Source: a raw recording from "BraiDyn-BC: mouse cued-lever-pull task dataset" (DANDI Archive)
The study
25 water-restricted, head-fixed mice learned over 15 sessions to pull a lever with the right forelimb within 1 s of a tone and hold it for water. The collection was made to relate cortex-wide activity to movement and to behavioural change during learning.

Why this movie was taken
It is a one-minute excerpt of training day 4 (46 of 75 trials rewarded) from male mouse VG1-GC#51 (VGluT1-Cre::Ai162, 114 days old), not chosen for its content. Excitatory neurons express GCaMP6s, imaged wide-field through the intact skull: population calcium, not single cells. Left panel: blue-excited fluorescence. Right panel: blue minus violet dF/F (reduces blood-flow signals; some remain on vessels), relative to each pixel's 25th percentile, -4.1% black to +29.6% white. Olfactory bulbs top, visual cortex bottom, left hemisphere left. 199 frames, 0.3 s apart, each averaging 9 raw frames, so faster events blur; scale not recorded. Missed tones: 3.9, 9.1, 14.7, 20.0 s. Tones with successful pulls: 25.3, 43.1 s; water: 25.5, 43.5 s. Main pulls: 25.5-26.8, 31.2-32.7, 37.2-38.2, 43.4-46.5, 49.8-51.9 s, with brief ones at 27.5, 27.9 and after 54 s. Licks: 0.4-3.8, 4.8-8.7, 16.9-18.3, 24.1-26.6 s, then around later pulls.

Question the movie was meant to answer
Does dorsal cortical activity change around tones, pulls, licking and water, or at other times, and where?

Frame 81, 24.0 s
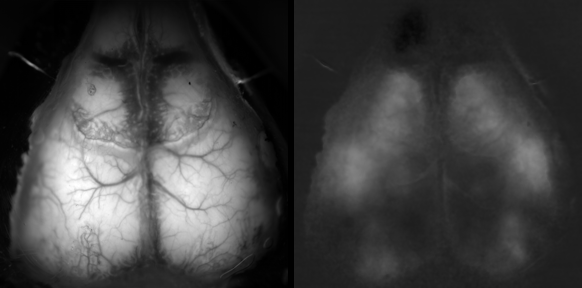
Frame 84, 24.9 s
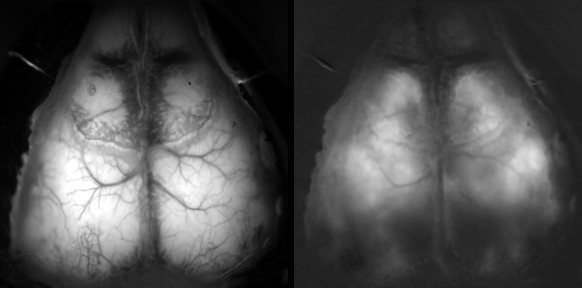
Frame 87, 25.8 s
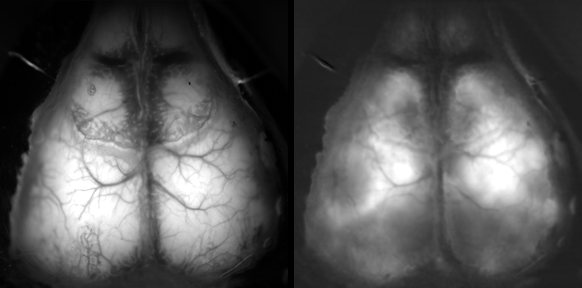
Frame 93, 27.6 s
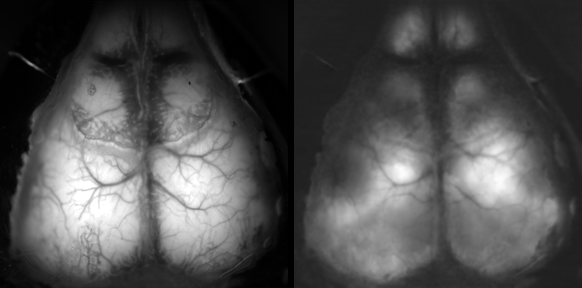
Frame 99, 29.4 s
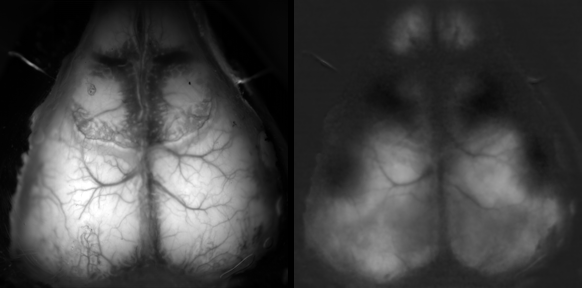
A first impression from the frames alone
The same four frontal and lateral sites light up together at some times and become focal troughs together at others. At 23.7 s compact frontal and lateral foci are active on both sides against a quiet background. At 29.4, 39.0 and 47.4 s, focal troughs appear at nearly the same four places while the limb-trunk patches between them are active. At 49.2 s the left frontal-lateral pair is active again. The notes describe these as separate collapses and foci; the near match in position suggests one network with two states. Linked whisker sensory and motor cortex is an established circuit, so this network might be suppressed as a unit after a pull while limb areas stay engaged, perhaps because whisking stops or through lateral inhibition. The troughs are near the black limit of the display, and residual blood-flow signal could deepen them.

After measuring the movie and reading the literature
Four linked cortical sites rise and fall together
In one minute of imaging from a head-fixed mouse, two frontal and two side patches of cortex tended to brighten and dim together, and after some lever pulls they fell to lows no deeper than those seen at other times while the limb areas between them stayed bright.

Whether the mouse stopped whisking or licking at these moments, and which cortical areas these are, could not be tested: no face video or atlas was available.

What is seen: before 24 s two frontal and two lateral patches brighten against a quiet background; later nearly the same places go dark while limb areas between them stay bright. The match is good laterally and loose frontally, where trough centres sit up to 23 pixels away. At 29.4 s only the frontal pair is low, the lateral pair joining 0.6 s later; at 49.2 s the left pair is active almost alone. "One network" is therefore a tendency.

That tendency is real. Frontal and lateral signals correlate at 0.83 and 0.92, survive removal of global or limb signal, and share highs and lows beyond a time-shift null in 6 of 6 clips from 4 mice, including a rest clip. Raw blue fluorescence shows the same coupling in all six. In the same mouse's other clips it weakens after global regression, and in two clips the right lateral site follows limb cortex slightly more closely.

The stronger claim, suppression as a unit after a pull, has mixed evidence. In the main clip joint lows with active limb cortex follow 7 of 8 pull ends, against 2.6 expected; in another mouse 3 of 12, against 1.4; in four clips 0 of 40. Joint lows in general are not enriched after pulls in the main clip (7 against 5.3), so the excess may reflect limb activity outlasting pulls. The troughs are no deeper than lows with quiet limb cortex, also without quartile selection.

Processing matters. The per-pixel 25th-percentile baseline turns an ordinary low dark, violet subtraction inflates limb brightness, and in raw blue the dissociation falls from 12 frames to 5. Averaging nine frames, with slow GCaMP6s decay, could hide sequences and prolong limb signal. This is one minute chosen without regard to content. These can create the striking contrast, not the coupling.

Best account, inferred: a known frontal-motor and whisker/face somatosensory network returns to its floor while limb cortex activity or indicator decay continues. The source paper reports secondary motor cortex recovering quickly while primary motor and upper-limb cortex stay raised, but nose cortex too. The nearest opened paper, PMC5328594, shows the bilateral barrel-motor network. What is left is a timing pattern in one clip, weakly present in another: low novelty.

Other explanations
1. Active suppression of the four sites as a unit after pulls. For: 7 of 8 pull ends in the main clip and 3 of 12 in one other mouse exceed the null. Against: not deeper than pull-free lows; 0 of 40 pull ends in four other clips; joint lows alone not enriched after pulls in the main clip. In rec_16131140 joint lows followed 12 of 12 pull ends (null 95th 11) and in rec_16130722 12 of 14 and in rec_16130799 8 of 12 (at, not above, the null 95th of 12 and 8), a weak hint in its favour. About 10%.
2. Blood-flow or correction artefact. Troughs and coupling persist in raw blue, but limb brightness is partly inflated and the dissociation shrinks from 12 to 5 frames. As cause of troughs under 5%; as contributor to the contrast, likely.
3. Broad shared fluctuation rather than four discrete sites. Seed maps show a wide frontal-lateral band in several clips, and global regression can itself create negative correlations with limb. About 10%; it grades into the best explanation.
4. Site identity: mouth/lick areas rather than whisker areas. Not testable here.

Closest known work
Nearest: PMC5328594 (opened): spiking of single barrel-cortex neurons maps to barrel and motor cortex of both hemispheres in wide-field GCaMP, matching consensus seed-pixel networks. Same: the bilateral barrel-motor network. Differs: spontaneous activity, no pulls. Left as new: only that, in this clip, joint lows with limb still high followed 7 of 8 pull ends.
PMC8285666 (opened): orofacial sensorimotor cortex is deactivated while whisker and limb/trunk areas activate, supported by spikes and a causal test. Differs: whisker-delay task, tongue-jaw areas.
PMC9671502 (opened): wide-field lever pulls, mainly before the pull; passages read do not give this pattern.
PMC10860602 (opened): wS1 whisking activity does not need wM1 input, a caution on mechanism.
PMC6608481 was tried but is not open. PMC12948315 abstract only: mouse co-activation patterns, a lead.

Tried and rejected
Haemodynamic cause of the troughs: rejected from raw blue, though it inflates limb contrast. Display floor or duplicate frames: not the cause. Pure global signal: rejected by regression and shift-null. ROI placement: counts stable to 8-px jitter. Depth beyond resting lows: not supported, with and without quartile selection. Post-pull timing: above null in 2 of 6 clips. A check failed on an import and was rerun as a check. Searches 19-22, 24-26, 30, 31, 37 found no exact match; keyword searches of titles and abstracts, so weak evidence.
Corrections to the first version: the same mouse's other task clip is 13 days later and its rest clip 5 days earlier; implied violet at the four sites reached 3-5% early in the clip, not "mostly within 2%" throughout.

